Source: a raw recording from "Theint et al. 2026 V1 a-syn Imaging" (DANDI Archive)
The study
Lewy body dementias involve alpha-synuclein aggregates in cortical neurons and impaired visual perception. Thy1-jRGECO1a mice were injected in primary visual cortex (V1) with alpha-synuclein pre-formed fibrils, which seed aggregates, or a control solution, then imaged awake through a cranial window over months.

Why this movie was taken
It is one of many recordings of spontaneous and visually evoked activity, not chosen for its content; it may be uneventful. Awake, head-fixed mouse 698, upper layers of V1, 5 months after injection; fibril or control is not stated. Two-photon imaging of jRGECO1a, a red calcium indicator that brightens in neurons and processes when they fire; it does not report aggregates. Left: fluorescence. Right: the same field as dF/F over each pixel's 30th percentile, black 0% to white +60%; faint flickering grain is photon noise. By protocol, gratings in one of 8 directions last 1 s, with 3 s of gray between, shown to the opposite eye; onsets and directions are not in the file. Excerpt: raw frames 265-864 of 1500 at 10 Hz, 4 averaged per frame (0.4 s), 150 frames, 0-59.6 s. Pixels 1.1 µm. Rigidly aligned and smoothed; motion in depth and bleaching uncorrected; view may be rotated or mirrored.

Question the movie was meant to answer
What activity, if any, do neurons and processes in this field show while gratings are presented, where and when?

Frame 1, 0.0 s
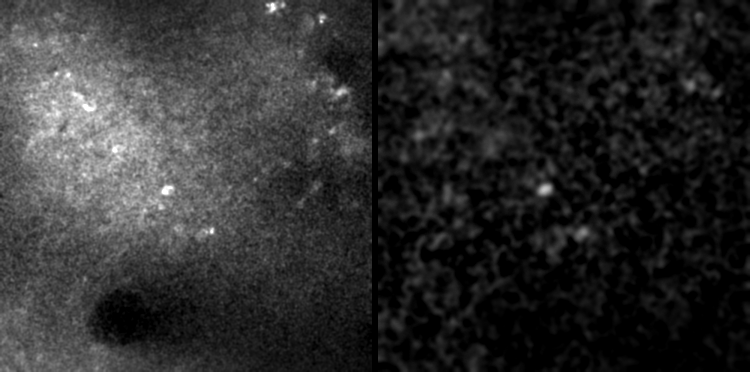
This field is upper-layer mouse V1, where pyramidal neurons receive thalamic and local cortical input amid a dense neuropil of dendrites and axons. Spikes open voltage-gated calcium channels, and synaptic input can add calcium through NMDA receptors; jRGECO1a binds that calcium and brightens within tens to hundreds of milliseconds. In V1 neurons of anaesthetised Thy1-jRGECO1a mice the signal halves within about 0.11-0.18 s of the last response peak (PMC6181368), so each 0.4 s frame blends nearby spikes and a brief burst may fill only one frame. In mouse V1 generally, many neurons prefer particular grating orientations or directions, so successive gratings should recruit different subsets, while running and arousal alter the gain. The recording asks which elements become active and when; it cannot show aggregates, and this animal's treatment is unstated.

At this moment the network is mostly quiet. Neuropil supplies a diffuse baseline glow, strongest on one side, with few recognisable cell bodies, so the plane probably lies largely among processes. The dark oval is probably a blood vessel, which lacks indicator. At the tapering end of the richest neuropil, one compact structure of about soma size stands some 40% above its own baseline in dF/F, with a weaker one nearby, consistent with calcium in a small soma or thick process. Several equally bright spots show little elevation, so their brightness alone is not activity; jRGECO1a trapped in lysosomes, known in this mouse line (PMC6181368), or lipofuscin could supply it. A single frame cannot separate firing from a small shift in depth, or tie it to a grating.

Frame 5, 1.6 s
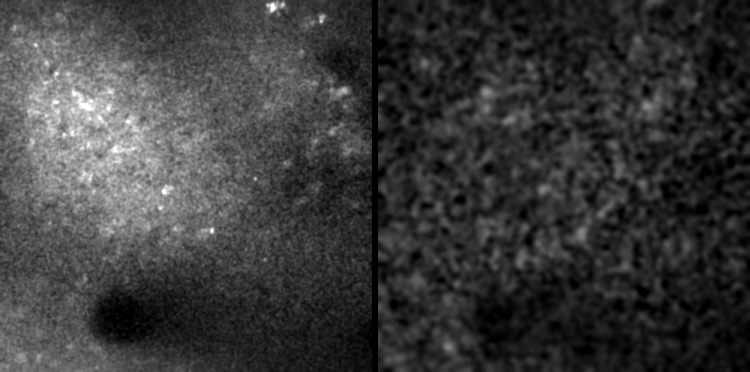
The neuropil brightens together by 1.6 s: fluorescence across the field rises about 5% in one frame, relatively more in the tissue around and beyond the presumed vessel than in the upper tissue. Shared synaptic drive, with calcium entering many fine dendrites and axons at once, would produce this pattern, and either a grating or a change in arousal could supply it. The bright indicator-rich deposits do not brighten together with the neuropil, which favours calcium over a general change in brightness or focus, although movement in depth cannot be excluded.

Before this, the compact structure acts alone. Its dF/F fades from about 43% to 15% over 0.8 s and returns to about 41% at 1.2 s while its surroundings stay quiet, then falls to roughly half its excess one frame later. Two brief bursts of spikes in one small soma or thick process would explain this, because calcium clearance and jRGECO1a unbinding are fast enough for both declines. The weaker neighbour does not share its second rise, but brightens modestly with the neuropil at 1.6 s.

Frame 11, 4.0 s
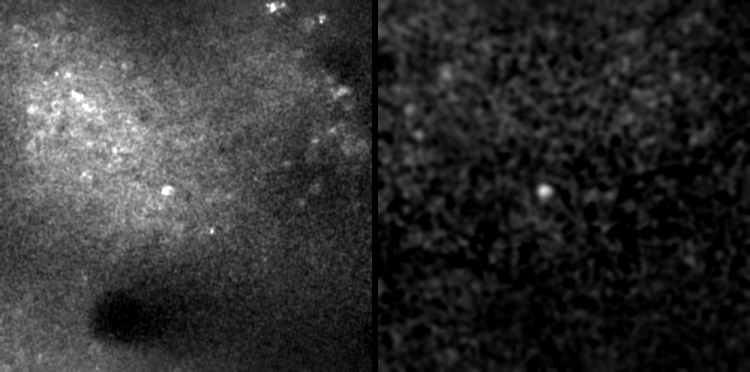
Two compact elements become active in succession within two broad neuropil episodes. The neuropil's first elevation lasts to about 2.4 s; by 2.8 s the vessel-side tissue has dropped sharply while the upper tissue stays raised. A second neuropil rise at 3.2-3.6 s favours the upper and richest tissue, so local populations, rather than one uniform network, are driven in turn. It fades by 4.0 s.

In the core of the richest neuropil, an element beside an elongated bright profile is strong at 2.8 s, reaches about 60% dF/F at 3.2 s and is lost in the raised neuropil at 3.6 s. At that moment the element seen at 0.0 and 1.2 s, at the neuropil's tapering end, reaches its own peak near 60%; it was moderately raised at 3.2 s and remains well elevated at 4.0 s. This third rise at one place suggests a single small soma or thick dendrite firing repeatedly. jRGECO1a in Thy1 mice can clear most of its signal between two frames (PMC6181368), so the first element's quick loss fits a burst that ended, while the slower fall of the second suggests continued spikes. Different grating preferences could separate the two, but they peak only 0.4 s apart and no stimulus timing is available.

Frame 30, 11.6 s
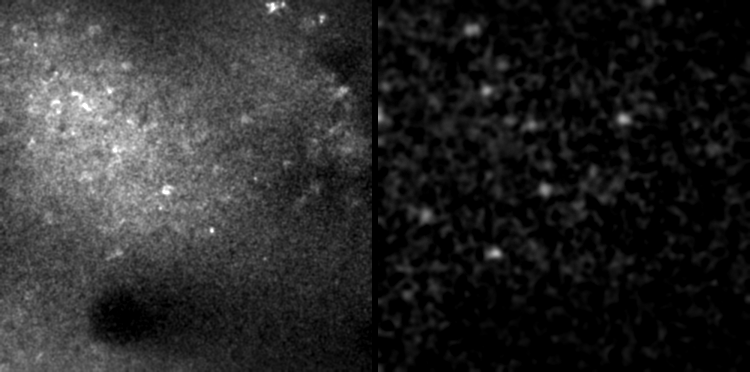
Several compact elements scattered across the field are active together by 11.6 s, while the neuropil between them falls to its lowest dF/F of this interval. Sparse firing of individual neurons with little shared drive would look like this; a small shift in depth remains possible, but the persistent bright deposits give no sign of one. One of these elements was already raised at 11.2 s, and a short process near the presumed vessel was not distinct at 10.4 s.

Earlier, the element at the neuropil's tapering end weakens through 4.8-5.2 s and is nearly gone by 6.4 s, then peaks again at 7.2 s and is back at 11.6 s, so one neuron or process probably fires repeatedly. Around 8.0 s a separate element in the dimmer tissue brightens strongly on a neuropil rise, and a weaker one at the vessel-facing edge of the richest neuropil joins it; the neuropil sinks and rises equally again at 9.2 s. These are candidates for shared synaptic drive.

A regional pattern also begins to show. The vessel-side tissue rises relative to the upper tissue at about 1.6-2.0, 5.6-6.4 and 10.0-10.4 s, spacing that suits the 4 s grating cycle, although three repeats could still be coincidence.

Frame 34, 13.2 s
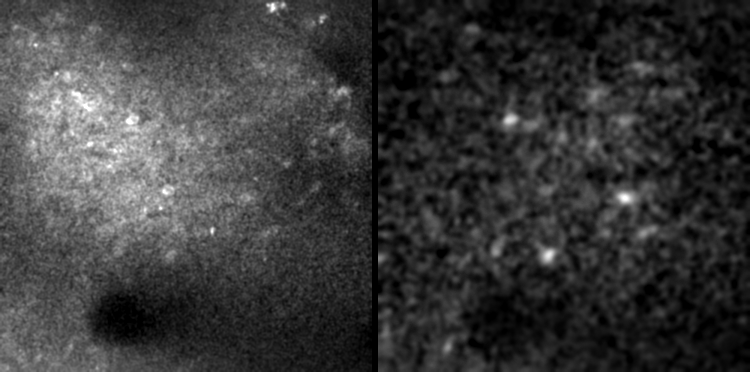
One short process near the presumed vessel is active largely alone, and then the wider network brightens. The process strengthens from 11.6 to 12.4 s, lengthening as it does, while the other elements fade and the neuropil stays low; it then weakens, with about half its signal left at 13.2 s. Spikes or local dendritic input sustaining calcium for about a second, followed by clearance, would fit this course, so real activity is a better reading than focus for its appearance at 11.6 s, although its changing shape could still reflect a tilted dendrite crossing the plane.

From 12.8 s the neuropil rises across much of the field, further at 13.2 s, and proportionally most in the vessel-side and dimmer tissue, as expected if shared synaptic drive, from a grating or arousal, loads many fine processes with calcium there. Two compact elements strengthen over both frames, one in the dimmer tissue reaching more than 50% dF/F, and a third appears between the richest neuropil and the vessel at 13.2 s, consistent with neurons recruited by that drive.

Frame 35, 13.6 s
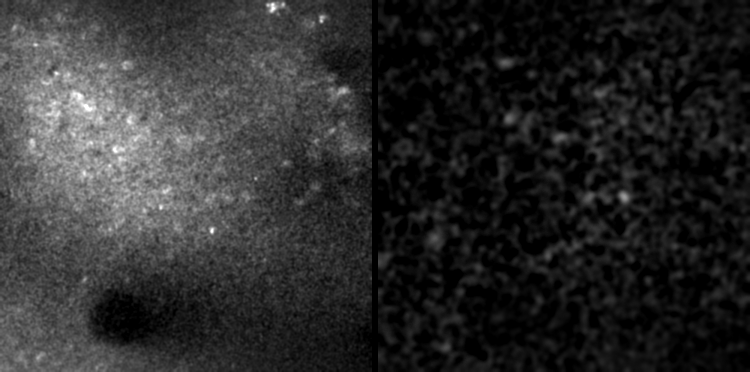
The neuropil's shared elevation collapses unevenly: between 13.2 and 13.6 s, dF/F falls to near or below baseline over the upper and richest tissue, while the vessel-side tissue drops only to about its average. When synaptic drive stops, calcium pumps and buffers clear the fine processes and jRGECO1a releases its calcium; in Thy1-jRGECO1a V1 neurons half the signal goes in under 0.2 s (PMC6181368), so a fall this quick needs no movement. Several bright deposits stay put with no matching loss of contrast, which also argues against a large shift in depth, although a small one remains possible.

The three strongest compact elements dim together. Two lose more than half their excess but persist, and the one nearest the presumed vessel falls further, close to its surroundings. Calcium clearance after a brief shared burst would produce all three declines, with differences set by how late in the earlier frame each neuron stopped firing.

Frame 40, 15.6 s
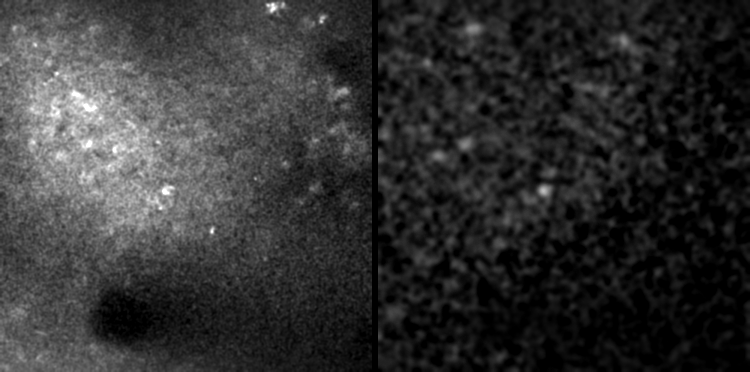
One compact element at the tapering end of the richest neuropil is the clearest candidate for firing here, and it is the same site that was active at 0.0, 1.2, 3.6, 7.2 and 11.6 s. It appears by 15.2 s and stays elevated, about equally, at 15.6 s, when a matching bright profile stands out in the fluorescence. Spikes spread over both frames in a small soma or thick dendrite would fit, and the recurrence makes one repeatedly firing neuron likely.

Its neighbours are briefer. An equally strong element beside it is lost within that 0.4 s, as is one next to the presumed vessel; another, higher in the field, fades. Short bursts followed by rapid calcium clearance could explain this, because jRGECO1a can lose most of its signal in one frame interval (PMC6181368); movement in depth is possible but not required.

Before this, at 14.0 and 14.4 s, the neuropil is raised mainly in the vessel-side tissue, by about 3-4% of its fluorescence against 0-1% in the upper tissue, without strong compact activity, and it falls everywhere by 14.8 s. This is the fourth such regional rise at close to 4 s spacing, which makes a grating-driven response plausible. The modest rise at 15.6 s favours the richer neuropil instead.

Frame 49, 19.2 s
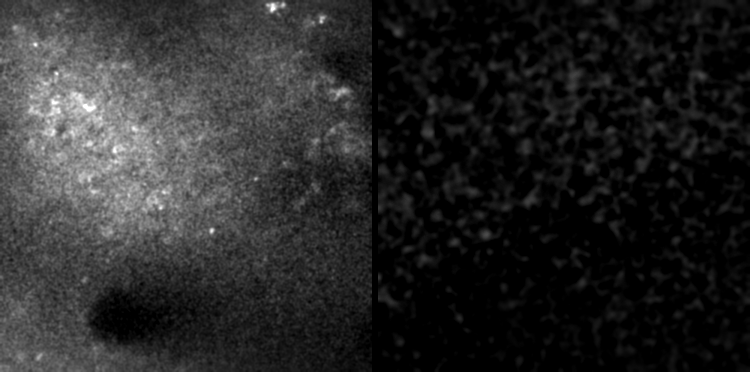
Single compact elements fire one after another before the network falls quiet. The candidate at the neuropil's tapering end weakens by 16.0 s, partly recovers at 16.4 s and leaves only a trace at 16.8 s, so it probably fired more than once. An element beside it, seen at 15.2 s, returns at 16.4-16.8 s, and the one on the vessel-facing edge that brightened at 8.0 s is raised again at 16.8-17.2 s.

At 17.6 s a neighbour of that vessel-edge element becomes very bright, near 60% dF/F, while the neuropil rises across most of the field, most strongly on the vessel side. A strongly driven neuron within shared input could do this. Its loss of about three-quarters of its excess by 18.0 s is within reach of jRGECO1a in Thy1 mice (PMC6181368). The vessel-side elevation lasts through 18.4 s while the upper tissue returns to baseline, another repeat of the roughly 4 s regional rise.

The element in the richest neuropil at 18.4 s is the core element that peaked at 3.2 s. A ring-like profile, probably a soma with a dim nucleus, lay there at 16.0 s without elevated dF/F, so a spike burst probably brightened it, though focus could still contribute.

By 19.2 s no compact element stands out and neuropil dF/F is low, most simply meaning little network activity.

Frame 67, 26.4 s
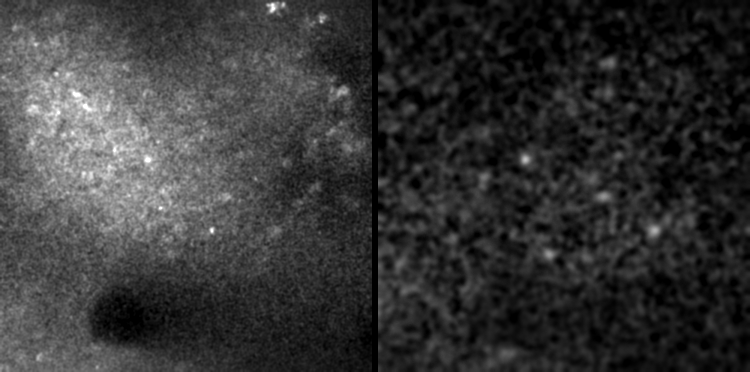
The network alternates between regions, falls nearly silent, then recovers with sparse compact activity. At 20.0 s the vessel-edge element, also active at 8.0 and 16.8 s, brightens again. At 20.4 s neuropil dF/F rises mostly in and above the richest region; by 21.6-22.4 s the elevation belongs to the vessel-side tissue, about 4-6% up in fluorescence while the upper tissue is near its average. That rise falls at the same point of a 4 s cycle as those at 1.6, 14.0 and 17.6 s, so a regional response to gratings now explains it better than tissue tilting through focus.

From 22.8 to 24.0 s, dF/F is near or below baseline almost everywhere. The neuropil loses 5-8% of its fluorescence while the bright deposits keep their contrast, so a real drop in background calcium activity is likelier than a defocused plane. A weak, even neuropil rise returns by 25.2 s.

At 26.0-26.4 s the vessel-side tissue rises again, more than the upper tissue. One element on the vessel-facing side of the richest neuropil stands out, with a matching bright spot in fluorescence, and a second is nearly as strong in the dimmer tissue; a weaker one marks a site active at 13.2 s. Spike bursts in small somata or dendrites, recruited with the regional drive, could explain them; later decay would help show whether they fired.

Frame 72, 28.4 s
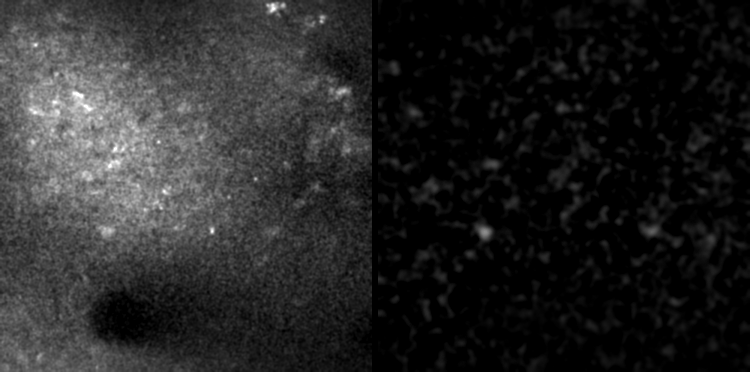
Two compact elements show calcium time courses that fit firing, while the shared neuropil signal ebbs. At the outer edge of the richest neuropil, away from the vessel, one peaks at 27.2 s with a matching bright profile in fluorescence, then fades through 27.6 s to a trace by 28.0 s. A spike burst followed by a few later spikes would produce that graded decline; the same place brightened at 17.6 s. The vessel-edge element, seen before at 8.0, 16.8 and 20.0 s, brightens at 27.6 s and persists to 28.4 s, even as neuropil dF/F falls to or below baseline, so repeated spikes in one neuron probably sustain it.

Others are briefer. The element that stood out at 26.4 s drops to a trace within 0.4 s, and a very bright element in the upper neuropil lasts only the 26.8 s frame; single short bursts would clear this fast in Thy1-jRGECO1a mice (PMC6181368), so brevity does not count against firing. A companion in the dimmer tissue fades at 26.8 s but returns weakly at 27.2-28.4 s. The vessel-edge element's activity falls between the regional rises, in the part of the 4 s cycle when vessel-side neuropil is low, so it does not look driven by the same input.

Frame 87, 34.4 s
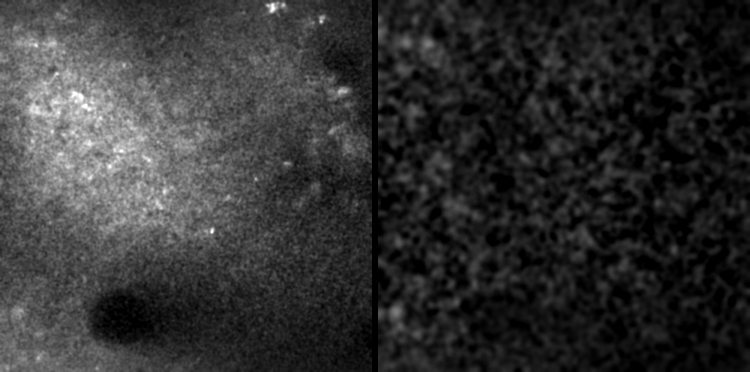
The network shifts from sparse, brief compact activity to a broad, weak neuropil rise by 34.4 s. The rise begins on the vessel side at 33.6-34.0 s, where fluorescence is about 4% up while the upper tissue is only 0-2% up, and spreads to the upper tissue at 34.4 s, with no strong compact element. The start matches the phase of the earlier vessel-side rises, and an equally timed, weaker one occurs at 29.6-30.4 s, so synaptic drive from successive gratings is the simplest explanation; arousal may supply the spread.

The best firing candidate is the element at the tapering end of the richest neuropil, little seen since 16.8 s. It is faint at 32.0 s, builds through 32.8 s to about 48% dF/F at 33.2 s with a matching bright profile in fluorescence, falls by half at 33.6 s and is no longer distinct at 34.4 s. A spike burst in a small soma, then clearance, fits this rise and fall. A second element, which brightened at 13.2 s, peaks at 32.8 s higher in the richer neuropil.

The vessel-edge element sustained at 28.4 s leaves a trace at 28.8 s and is gone by 29.6 s, compatible with clearance.

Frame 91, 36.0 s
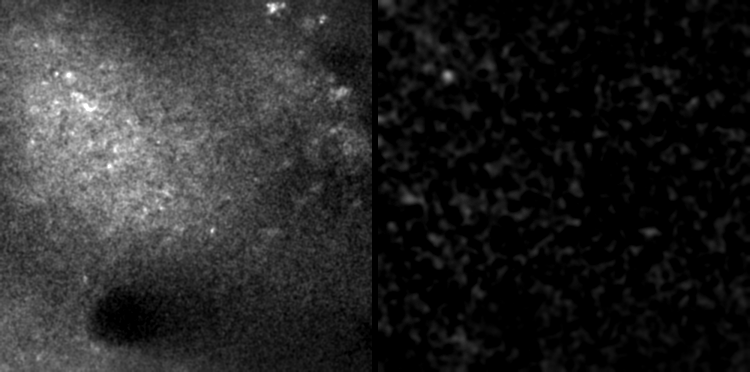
The shared neuropil signal drains away while small elements light up in turn. The rise at 34.4 s retreats first from the vessel-side and dimmer tissue, as after earlier regional rises, lingers in the richer neuropil through 35.6 s and is near or below baseline almost everywhere by 36.0 s. Synaptic drive ending at different times in two local populations, followed by calcium clearance, would suit this order, though uneven tilt out of focus could also produce it.

The best firing candidates include several that span two or more frames. At 34.8 s one element beyond the vessel brightens strongly for a single frame, and the outer-flank element that peaked at 27.2 s is raised again. Another, on the vessel-facing side of the richest neuropil and active at 26.4 s, appears at 34.8 s and persists at 35.2 s with a matching bright spot in fluorescence, then is lost. A short process in the dimmer tissue, also active at 26.4 s, peaks at 35.6 s and is nearly gone by 36.0 s, as clearance would allow. Within the richest neuropil, the core element seen at 3.2 and 18.4 s builds from 35.2 to 35.6 s and vanishes by 36.0 s, just as a neighbour is at its strongest. Brief spike bursts can come and go this fast with jRGECO1a, so these handovers are compatible with different neurons firing in turn.

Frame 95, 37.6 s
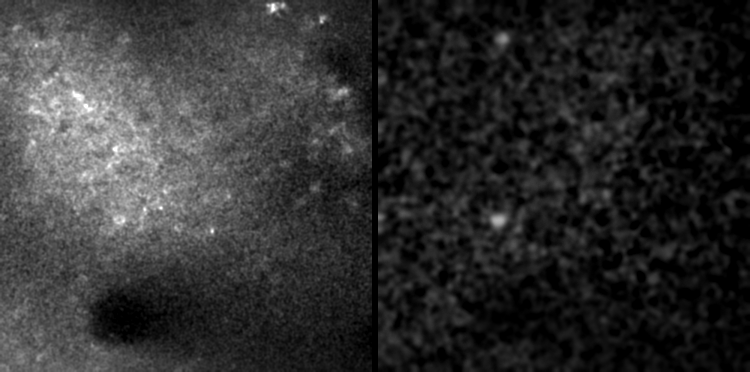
The network moves from near-silence at 36.4 s into a broad, weak neuropil rise that builds by 36.8 s and persists at 37.6 s. Renewed synaptic drive loading many fine processes with calcium would fit. The upper tissue leads and the vessel-side tissue joins at 37.2-37.6 s, when its roughly 4 s regional rise would be due, so grating-driven input may add to a wider change in arousal.

On the flank of the richest neuropil, one element shows at most a trace at 36.8 s, then becomes very bright, over 50% dF/F, at 37.2 s with a matching fluorescent profile, and is gone by 37.6 s. A short spike burst could drive that onset, and with half-decay times as short as 0.11 s in some Thy1-jRGECO1a lines (PMC6181368) clearance alone could nearly remove it by the next frame. Two other elements have appeared by then. The stronger one, on the vessel-facing side, matches a small ring-like profile, probably a soma with a dim nucleus, and it is the site that flared at 17.6 s, 20 s or five grating cycles earlier. The same neuron responding to a favoured stimulus is an attractive reading, but two events without directions cannot establish it.

The element seen at 36.0 s disappears by 36.4 s, as a brief burst would.

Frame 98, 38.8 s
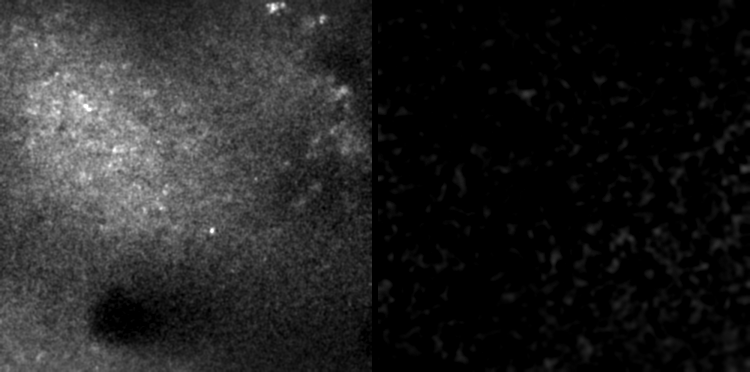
The network falls back to near-silence, its shared neuropil signal draining over about 1.2 s. The upper and richer neuropil returns to baseline first, by 38.0-38.4 s, while the vessel-side tissue stays 2-3% up in fluorescence until 38.4 s; both are 3-5% below average at 38.8 s. Synaptic drive ending, with pumps clearing calcium from fine processes and jRGECO1a releasing it, would fit this decline. The lingering vessel-side signal occupies the same part of the 4 s cycle as earlier regional rises, so it probably reflects grating-driven input outlasting the wider drive, rather than tissue tilting through focus. Bright deposits keep their contrast as the neuropil dims, which supports a real loss of activity.

The two compact elements at 37.6 s are both gone by 38.0 s, and the probable soma's ring-like profile fades from fluorescence too. A burst that ended within the earlier frame could clear this quickly (PMC6181368), so their loss does not weaken the case for firing. Only faint, brief patches follow.

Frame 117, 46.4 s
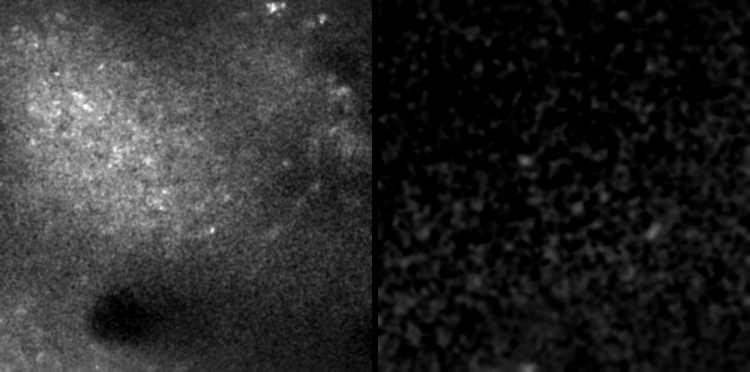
The network alternates between near-silence and broad neuropil rises, with compact elements peaking near some of them. The strongest event comes at 40.8 s, before the neuropil has risen much: the vessel-edge element reaches about 60% dF/F with a bright matching profile, and a neighbour brightens with it. Both are weaker at 41.2 s as the neuropil spreads, and at most a trace remains at 41.6 s, so spike bursts followed by calcium clearance are likely. This is the site active at 8.0, 16.8, 20.0 and 27.6-28.4 s, always between the vessel-side rises.

By 43.6-44.0 s the neuropil rises again, at 44.0 s only in the upper and richer tissue, and a different element builds through 44.0 s to a peak at 44.4 s, with a matching fluorescent profile; little remains by 45.2 s. Its peak follows the first by 3.6 s, near the 4 s stimulus cycle, but two different elements do not establish a grating response.

The vessel-side and dimmer tissue is raised relative to the upper tissue at 42.0-42.4 s and again at 45.6-46.4 s, continuing the 4 s rhythm. A short segment brightens along a thin process in the dimmer tissue, probably a dendrite, at 46.0-46.4 s; it was also active at 26.4 and 35.6 s, so local calcium entry is at least as likely as refocusing.

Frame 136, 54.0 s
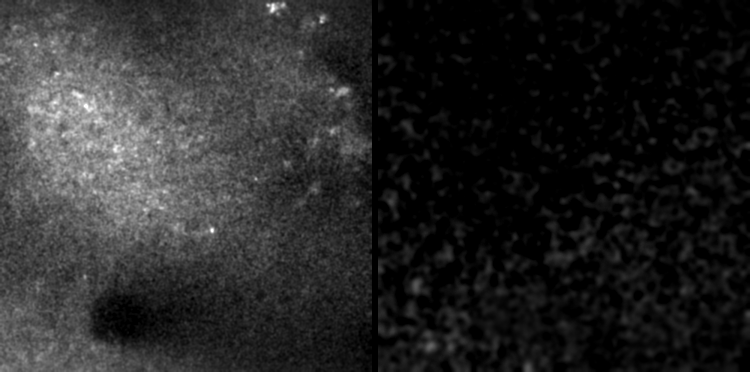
The network cycles between near-silence and weak neuropil rises, with recurring compact elements standing out. By 47.6 s dF/F is near or below baseline almost everywhere. At 48.8 s the upper and richest neuropil rises, and the core element, at one end of a persistently bright elongated profile, brightens strongly with matching fluorescence through 49.2 s, when the element at the neuropil's tapering end joins it weakly. The core site was active at 3.2, 18.4 and 35.6 s, so a spike burst in the same soma or dendrite is plausible; its absence at 50.4 s fits calcium clearance.

From 49.6 to 50.4 s the vessel-side tissue takes over, 3-5% up in fluorescence against 0-1% above. At 50.8 s the dendritic segment that brightened at 46.4 s rises again and stays elevated to 52.0 s, longer than one burst and suggesting sustained input or firing. The vessel-edge element joins at 51.6 s and is stronger at 52.0 s, once more between vessel-side rises. Both are gone by 52.8 s, when most of the field is quiet again.

By 53.6-54.0 s only a weak rise remains, favouring the vessel side and dimmer tissue as at 46.4 and 50.0 s. These repeats every 4 s, in one region, are what a local response to gratings would produce; recurring tilt locked to the stimulus is a weaker alternative.

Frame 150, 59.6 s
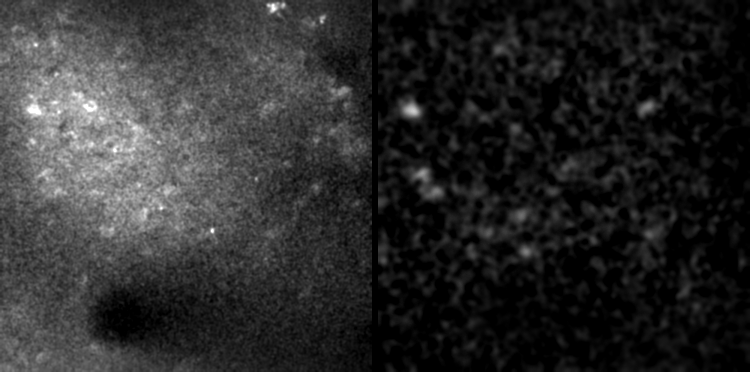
The network passes from near-silence through three brief periods of compact activity. By 54.8 s dF/F is near or below baseline almost everywhere. At 55.6-56.0 s a weak neuropil rise is accompanied by two small elements, one in the dimmer tissue peaking at 55.6 s and the vessel-edge element peaking at 56.0 s with a matching fluorescent profile. The latter is still raised at 56.4 s and both are gone by 56.8 s, as clearance allows.

At 58.4 s the neuropil jumps to its highest level of this interval, about 7% up on the vessel side against 2% in the upper tissue, and the dendritic segment in the dimmer tissue brightens with two further elements. All three sites were active at 26.4 s too, near the same point of the 4 s cycle, so shared grating-driven input is a good candidate; the rise has ended by 58.8 s.

By 59.6 s the outer-flank element becomes very bright in both dF/F and fluorescence, with a weaker pair nearby and another in the dimmer tissue. It was faintly raised at 56.0 s and had peaked at 17.6, 27.2 and 34.8 s, so one soma or dendrite probably fires repeatedly. The core element peaks at 59.2 s and looks ring-like with little dF/F at 59.6 s, which rapid clearance or a small depth change could explain. These late peaks have no fixed place in the 4 s cycle.

